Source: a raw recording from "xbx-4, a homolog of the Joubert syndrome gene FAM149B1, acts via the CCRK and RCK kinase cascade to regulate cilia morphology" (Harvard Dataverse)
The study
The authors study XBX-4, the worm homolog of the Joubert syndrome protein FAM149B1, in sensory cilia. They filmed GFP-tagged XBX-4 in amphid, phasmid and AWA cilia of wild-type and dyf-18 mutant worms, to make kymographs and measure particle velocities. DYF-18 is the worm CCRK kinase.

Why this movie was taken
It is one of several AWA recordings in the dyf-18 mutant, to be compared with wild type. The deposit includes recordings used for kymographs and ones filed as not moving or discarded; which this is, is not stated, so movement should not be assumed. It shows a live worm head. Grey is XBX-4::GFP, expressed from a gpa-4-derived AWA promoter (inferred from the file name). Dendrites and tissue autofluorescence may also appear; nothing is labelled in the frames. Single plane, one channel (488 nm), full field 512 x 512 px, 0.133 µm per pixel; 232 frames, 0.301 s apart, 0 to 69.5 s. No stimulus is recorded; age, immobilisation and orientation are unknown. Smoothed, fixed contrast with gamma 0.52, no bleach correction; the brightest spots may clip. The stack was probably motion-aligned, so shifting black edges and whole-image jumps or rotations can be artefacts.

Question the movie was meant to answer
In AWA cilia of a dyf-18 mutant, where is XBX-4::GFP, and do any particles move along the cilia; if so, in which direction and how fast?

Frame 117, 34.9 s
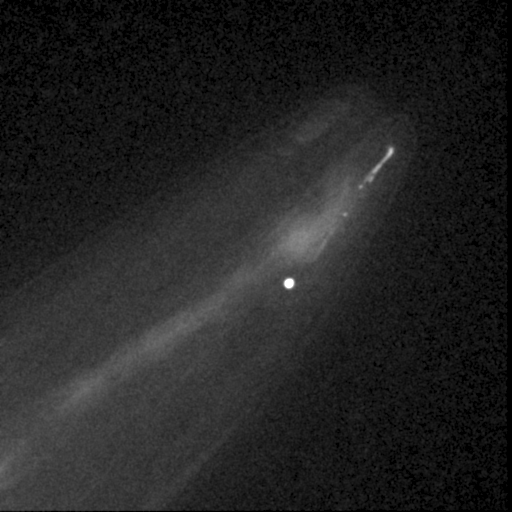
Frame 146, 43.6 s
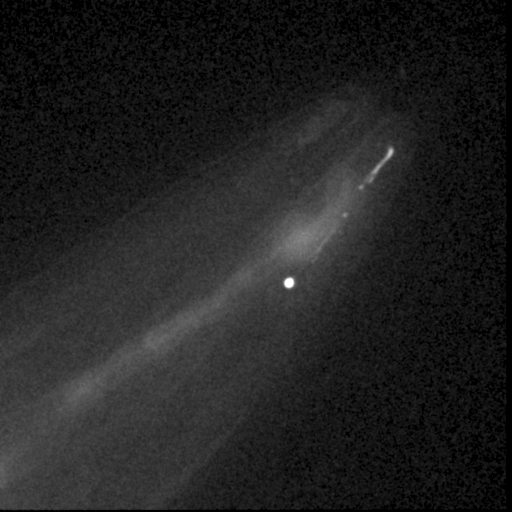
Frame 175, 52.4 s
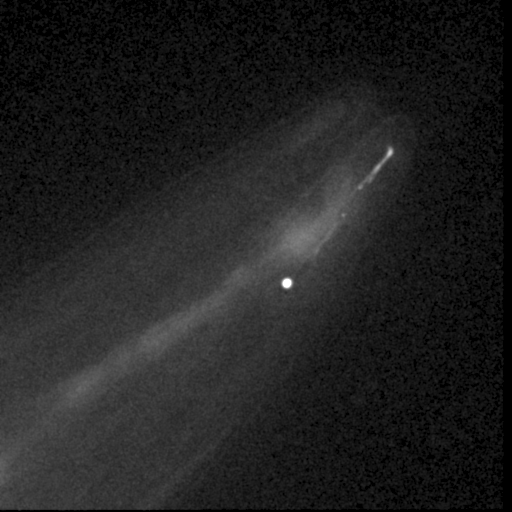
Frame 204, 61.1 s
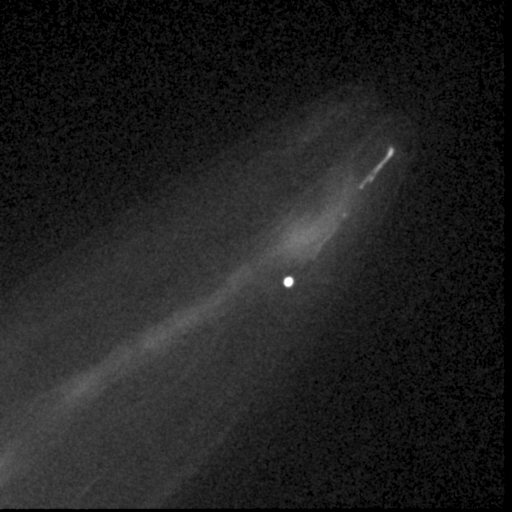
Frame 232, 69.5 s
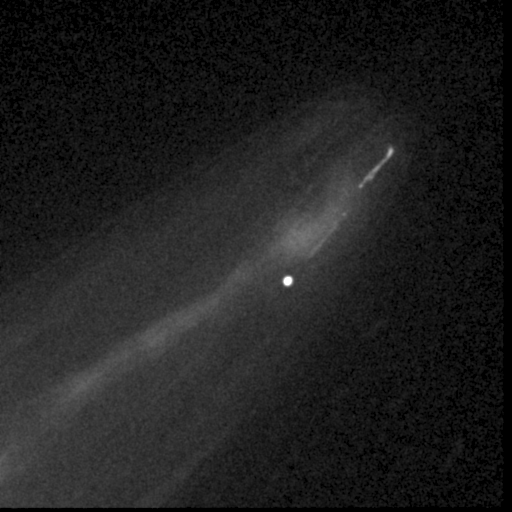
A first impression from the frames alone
XBX-4 movement shows up as outward-travelling gaps rather than bright particles, at about 0.3 µm/s. Two XBX-4-poor gaps, each well under 1 µm wide, pass outward along the shaft: the first at about 57 to 60.5 s, the second at about 59 to 69 s. A filled stretch follows behind the second, while the dots and nose-facing pool keep their spacing. A travelling deficit implies a nearly continuous outward stream with breaks in loading, so a kymograph analysis that looks for bright tracks could file this movie as not moving. The speed is at or below the slow end of IFT speeds reported in other C. elegans cilia, and below the 0.7 to 0.8 µm/s noted in one wild-type recording, so transport may be slower without DYF-18. That comparison rests on very few animals. A focal sweep along a tilted cilium is the main alternative.

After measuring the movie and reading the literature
A dim gap drifts outward along a cilium
In one mutant worm's sensory cilium, a labelled cilium protein showed no clear directed movement for about 55 seconds, and then one clear dim gap, confined mostly to one side of the cilium, slid outward at about a third of a micrometre per second.

What could not be tested comes first. There is no IFT or membrane marker, no raw unaligned stack, and no second animal with the same pattern, so cause and mechanism are open.

What is seen, in one cilium of one dyf-18 animal, is a roughly 6 µm rod filled with XBX-4, brightest at its nose-facing end. For 55 s I found no clear directed movement. That negative is limited: artificial gaps of 15% at 0.35 µm/s were recovered, but gaps of 20% at 0.7 µm/s were not, and an even stream would be invisible. Meanwhile the rear of the rod dimmed more than its middle. Then one clear gap, about 28% deep and 1.2 µm long, ran outward at 0.36 µm/s (0.30-0.46). An earlier gap is only 4% deep and seems faster, 0.66 µm/s. So the reader's speed holds for one of two gaps. The filled stretch behind is weaker than it looks: the rear rises a little (0.121 to 0.141), while the middle falls (0.241 to 0.179).

Could imaging have made it? Clipping, noise and my own registration did not. The deposit had probably been aligned already, and I could not check the raw data. Whole-shaft blur predicts 36% widening for a 27% loss; the gap is 3-6% wider in six of six positions, a small result against me, while summed light falls with the peak. The lost light is narrow and off-centre by at least 0.06 µm in four of six positions, and what remains shifts the other way. This argues against blur of the whole shaft and suggests a gap in one of two unresolved strands. It equally allows one strand to have bent or slipped, so that rival stays.

Outward tracks appear in three of five other movies: dyf-18_008 (0.44, ~0.52 µm/s), dyf-18_009 (0.40) and wild-type 049 (0.74). Two movies were unusable. None of the three showed a quiet spell followed by an isolated gap, and dark dips as deep occur in the other dyf-18 paths. Slower transport without DYF-18 fits three mutants and one wild type, which is too few.

The record says the authors made kymographs and velocities for this reporter and genotype; the paper could not be opened. The nearest result I opened is kinesin-II moving at 100-350 nm/s near the base of phasmid cilia. What is left as new is one travelling deficit. I judge outward transport the likeliest cause (~60%); stall and release is possible but inferred from one event.

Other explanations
1. One of two strands bends, slides or leaves the focal plane locally, ~22%. FOR: two strands at the base; lateral centre follows brightness (r = 0.75); loss is one-sided. AGAINST: straight outward course over ~3 µm at a speed like tracks elsewhere. Not excluded.
2. Focus sweep of the whole tilted shaft, ~10%. FOR: width +3-6% in 6 of 6 positions; optical sectioning can remove light with little widening. AGAINST: in a simulated pure blur, a 27% peak loss widens by 36% and keeps the ±0.8 µm sum at 0.99; measured sum fell with the peak (0.59-0.86); loss is off-centre.
3. Alignment or stretching artefact, ~4%. My registration is not the source, but the deposit itself was probably already aligned and the raw stack was not available. A rigid shift would not make one gap travel along the shaft.
4. Noise, bleaching, clipping, <3%.
5. Ordinary alternation of bright trains and dark spaces: a description, not an exclusion. Bright tracks with dark bands are plain in dyf-18_008 and 009, and fluctuations there are positively skewed (0.32-0.91) versus -0.20 here.

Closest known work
Nearest opened: PMC11043347 (passages). Kinesin-II in wild-type phasmid cilia rises from ~100 to 350 nm/s across the transition zone, then speeds up, with entry pauses of ~1 s. Same: slow outward speed of this order. Different: single motors, bright tracks, other neurons, no dyf-18. Left as new: an isolated outward-moving XBX-4 deficit in one dyf-18 AWA cilium after a quiet spell; 'new' only as far as I could read.
PMC8692433 (not opened): same worms, kymographs and velocities (from the record).
PMC11593760 (passages): AWA IFT kymographed in the proximal stalk, particles picked by hand.
PMC3555793 (opened): in IMCD3 cells IFT ~0.4 µm/s; knockdown of MOK, a DYF-5 homologue, raised anterograde speed to ~0.6, opposite to slowing.
PMC9391949 (passages): DYF-18 acts upstream of DYF-5 in AWA; morphology.
PMC13126320 (passages): xbx-4 behaviour; no transport in passages read.
PMC8500422 (search abstract only): CCRK and ciliary protein trafficking.
Burghoorn 2007 on DYF-5 and kinesin-2: memory only, not found.

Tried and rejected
Both gaps at 0.3 µm/s: holds for 1 of 2. Continuous stream: not seen before 55 s, within injection limits. My earlier 'the rear refilled': narrowed, the change is mostly mid-shaft loss. My earlier 'width unchanged': narrowed to +3-6%. Gap depth as a unique feature: rejected, other paths have dips as deep. Block-shuffle null: not informative, it keeps the gap. Rear dot as focus reference: no measurable signal at my coordinates. Whole-shaft blur: disfavoured by simulation and off-centre loss. dyf-18_003 (~3 µm/s, edge of search range, maybe dendrite) and wt_082 (head moves) excluded from speeds.

